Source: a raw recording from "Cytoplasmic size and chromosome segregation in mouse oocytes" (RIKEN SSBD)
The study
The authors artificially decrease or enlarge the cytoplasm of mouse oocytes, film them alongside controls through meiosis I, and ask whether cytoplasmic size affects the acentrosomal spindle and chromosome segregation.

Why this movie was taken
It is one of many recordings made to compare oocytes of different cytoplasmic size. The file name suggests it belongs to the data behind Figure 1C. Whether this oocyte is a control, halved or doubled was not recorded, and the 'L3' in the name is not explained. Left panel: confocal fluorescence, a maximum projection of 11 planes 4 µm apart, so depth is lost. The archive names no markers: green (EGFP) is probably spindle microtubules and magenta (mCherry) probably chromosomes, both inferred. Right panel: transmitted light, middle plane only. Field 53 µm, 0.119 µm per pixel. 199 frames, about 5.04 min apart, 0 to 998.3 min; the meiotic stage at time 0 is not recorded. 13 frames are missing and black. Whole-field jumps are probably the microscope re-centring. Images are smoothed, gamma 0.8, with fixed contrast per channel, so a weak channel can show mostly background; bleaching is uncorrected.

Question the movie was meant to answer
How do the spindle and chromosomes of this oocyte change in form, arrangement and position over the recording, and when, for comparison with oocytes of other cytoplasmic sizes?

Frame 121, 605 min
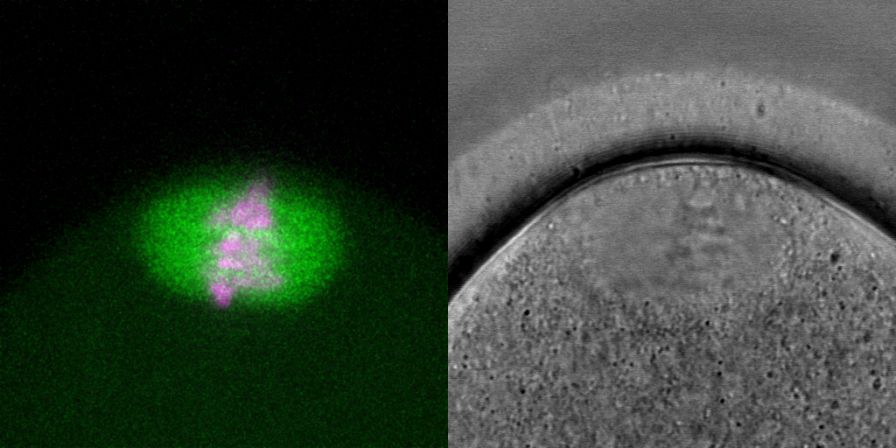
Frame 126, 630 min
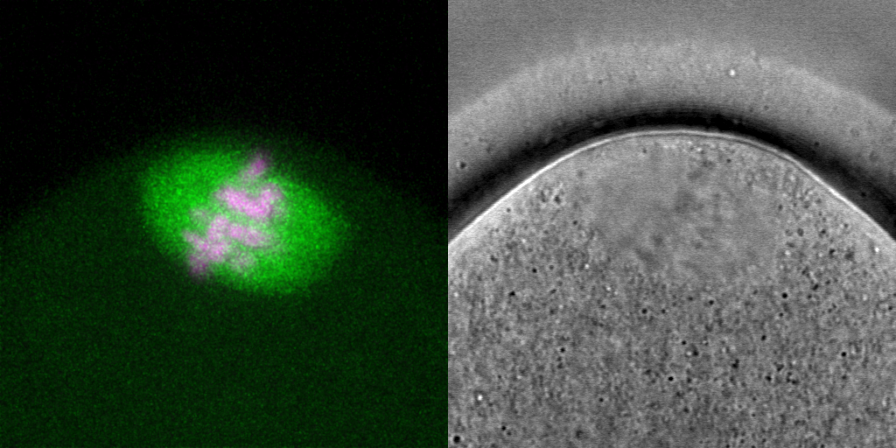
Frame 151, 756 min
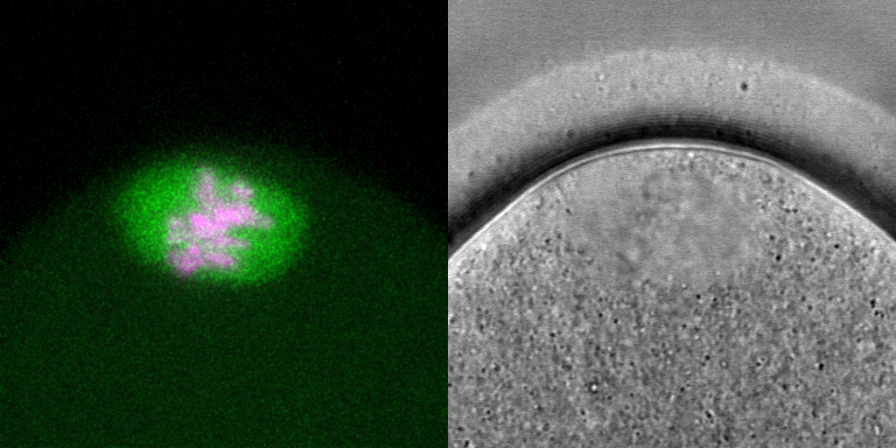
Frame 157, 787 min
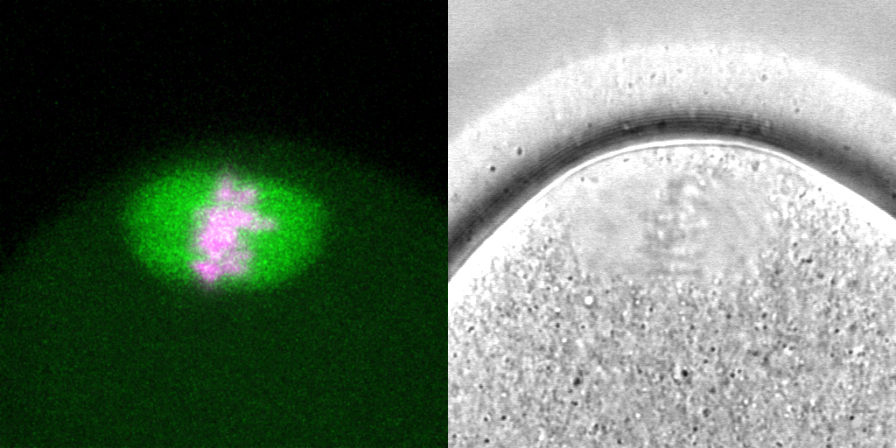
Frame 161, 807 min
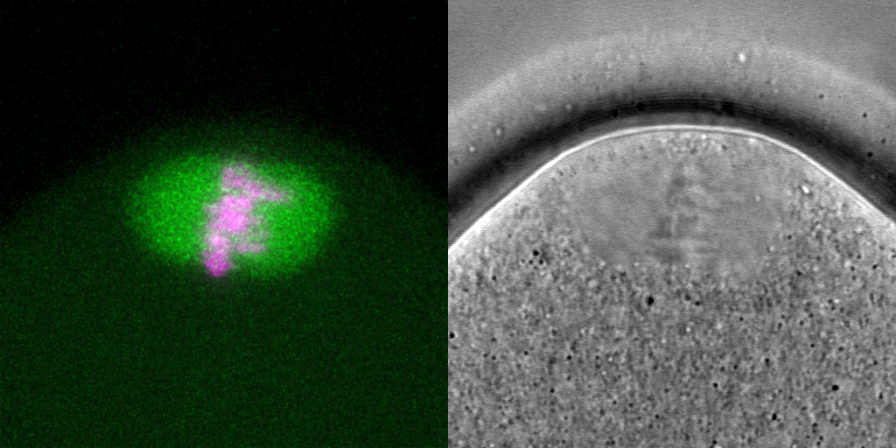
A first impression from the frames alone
Metaphase I does not end despite a stable bipolar spindle and a nearly aligned plate. Frames: the spindle keeps about 25-26 by 15 µm from 605 to 998 min and bivalents form near-metaphase bands (notably 892-933 min), but no homologue separation or polar body appears by roughly 15.5 h after nuclear breakdown. The notes record that two other oocytes of this data set divided about 7-9 h after breakdown. Inference: persistent checkpoint signalling from a few poorly attached bivalents, weak APC/C activation, or light or handling stress. Alignment itself took many hours, so the delay may begin in prometaphase.

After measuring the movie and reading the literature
An egg cell stalls before its first division
One filmed mouse egg cell built a two-ended spindle and gathered its chromosomes near the middle, yet had not begun to separate them about 15 hours after its nucleus broke down, which fits the ordinary share of cultured egg cells that fail to divide.

The cause of this stall could not be tested: the recording has no checkpoint or cyclin reporter, no same-day sibling and no frames after 998 min. What is shown is that one oocyte, about 15.4 h after its nucleus broke down, had not entered anaphase.

From frame 121 its bipolar spindle averaged 24.4 by 14.6 µm, slowly lengthening but briefly shortening to 22.1 µm. Two separated chromosome masses were found in 0 of 73 readable frames, while the same test detected anaphase in both movies that divided. The test does give false positives in early prometaphase, frames 26-44 here, so it is used only after that stage. A montage of all 73 frames shows no polar body, and the isolated missing frames could not hide a division.

The plate was tight only part of the time. Its spread was at most 2.0 µm in 32 of 73 frames, including 21 of 22 from 166 to 189, about 1.9 h. That is as tight as another oocyte in the two frames before it divided. But that other oocyte had also been tight at frames 55-59, long before dividing, so tightness in projection does not mean readiness. The plate loosened again at the end. Depth is lost in these images, and looser plates tended to coincide with shorter spindles, as tilt would produce; late in the movie the relation reversed, so tilt is not the whole explanation. The slow alignment before frame 121 is less certain, since a round spindle may be seen end-on.

Of four movies, two divided, about 7.5 and 8.7 h after breakdown, and two did not while filmed; the second undivided cell began with two nuclei and was followed for about 12.4 h. These few cells, of unrecorded treatment, support no claim about cytoplasmic size. Edge fits suggest this one was not clearly halved, no more.

Persistent checkpoint signalling is the likeliest mechanism, about 45%, because a single bivalent is reported to sustain it. Weak APC/C activity, damage that triggers the checkpoint without loss of attachment and an unrecorded drug remain possible.

Biologically the result is ordinary. Two opened studies report about 78% polar body extrusion in controls, so undivided oocytes are expected, although conditions differ. The nearest paper opened, on Cenp-V, films oocytes remaining in metaphase I. Only the source abstract was readable, and it does not mention undivided cells. Nothing new is established beyond this cell's time course.

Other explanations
1. APC/C, securin or cyclin B problem independent of the checkpoint, including low competence: about 20%. For: Cdc5L knockdown stops division with a normal spindle. Against: no protein was measured; the plate is not steady.
2. Light, injection or handling damage acting through the checkpoint: about 15%. For: DNA damage arrests meiosis I without loss of attachment or tension. Against: 2 of 4 similarly sampled movies divided and chromosome signal did not bleach. Dose unknown.
3. Undeclared drug arrest: about 5-10%. For: a later study with the same kind of imaging uses proTAME. Against: nothing in the record.
4. Cytoplasm size: about 5-10%. Partial-arc fits in frames 14-22 mostly give 70-80 µm diameter, but 59-69 µm in later frames when shape had changed; other3 about 58-64, other4 about 53-58. Not clearly halved; control and enlarged are not separated. The abstract says a large cytoplasm limits the block to anaphase, the opposite direction, although worse biorientation could delay it.
5. Missed anaphase or artefact: under 2%.
Also doubtful: that alignment itself took many hours. The round stage at 267-519 min may partly be an end-on view, as in other4, where a round array in frame 78 becomes a side-on plate by frame 89. This was not tested in 3D.

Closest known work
Nearest opened: PMC8586017, Cenp-V-null oocytes filmed staying at metaphase I, released by reversine; controls about 78% extrusion. Same: no first division in culture. Differs: genetic cause with misalignment.
PMC8282184 (opened): Cdc5L knockdown, normal spindles, low APC/C, no anaphase; controls 78.5%. Differs: knockdown, checkpoint-independent.
PMC5665484 (opened): checkpoint arrest after DNA damage without loss of attachment or tension. Differs: drug-induced.
PMC12457643 (opened): Kif11 haploinsufficiency, poor spindle elongation and delayed or blocked anaphase. Differs: genetic; here the spindle becomes bipolar.
PMC3220673 (opened): one bivalent keeps the checkpoint active. Differs: bisected oocytes.
PMC12214816 (opened): MPS1 inhibition speeds anaphase; proTAME holds metaphase I.
PMC7253481 (opened): same 11-plane, 4 µm imaging; passages read do not report this.
PMC12800424 (opened): used only for its references.
Left as new: nothing established; only this cell's time course.

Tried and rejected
Hidden anaphase: rejected after frame 121 (0 of 73 frames; 2 of 2 positive controls), with the detector's early false positives noted. Repeated frames: none. Bleaching: none in summed chromosome signal. Tilt as the whole cause of plate loosening: not supported late, but cannot be excluded as a contributor earlier. Exact size class: fits too variable. My first draft said the tight plate lasted over 2 h and counted 33 frames; the corrected values are about 1.9 h and 32 of 73, because frame 120 lay outside the interval. The first reader's comparison with two dividing oocytes is correct for those two but omits the third available movie, which did not divide. Plate values after anaphase in other3 and other4 mix neighbouring cells and were not used.

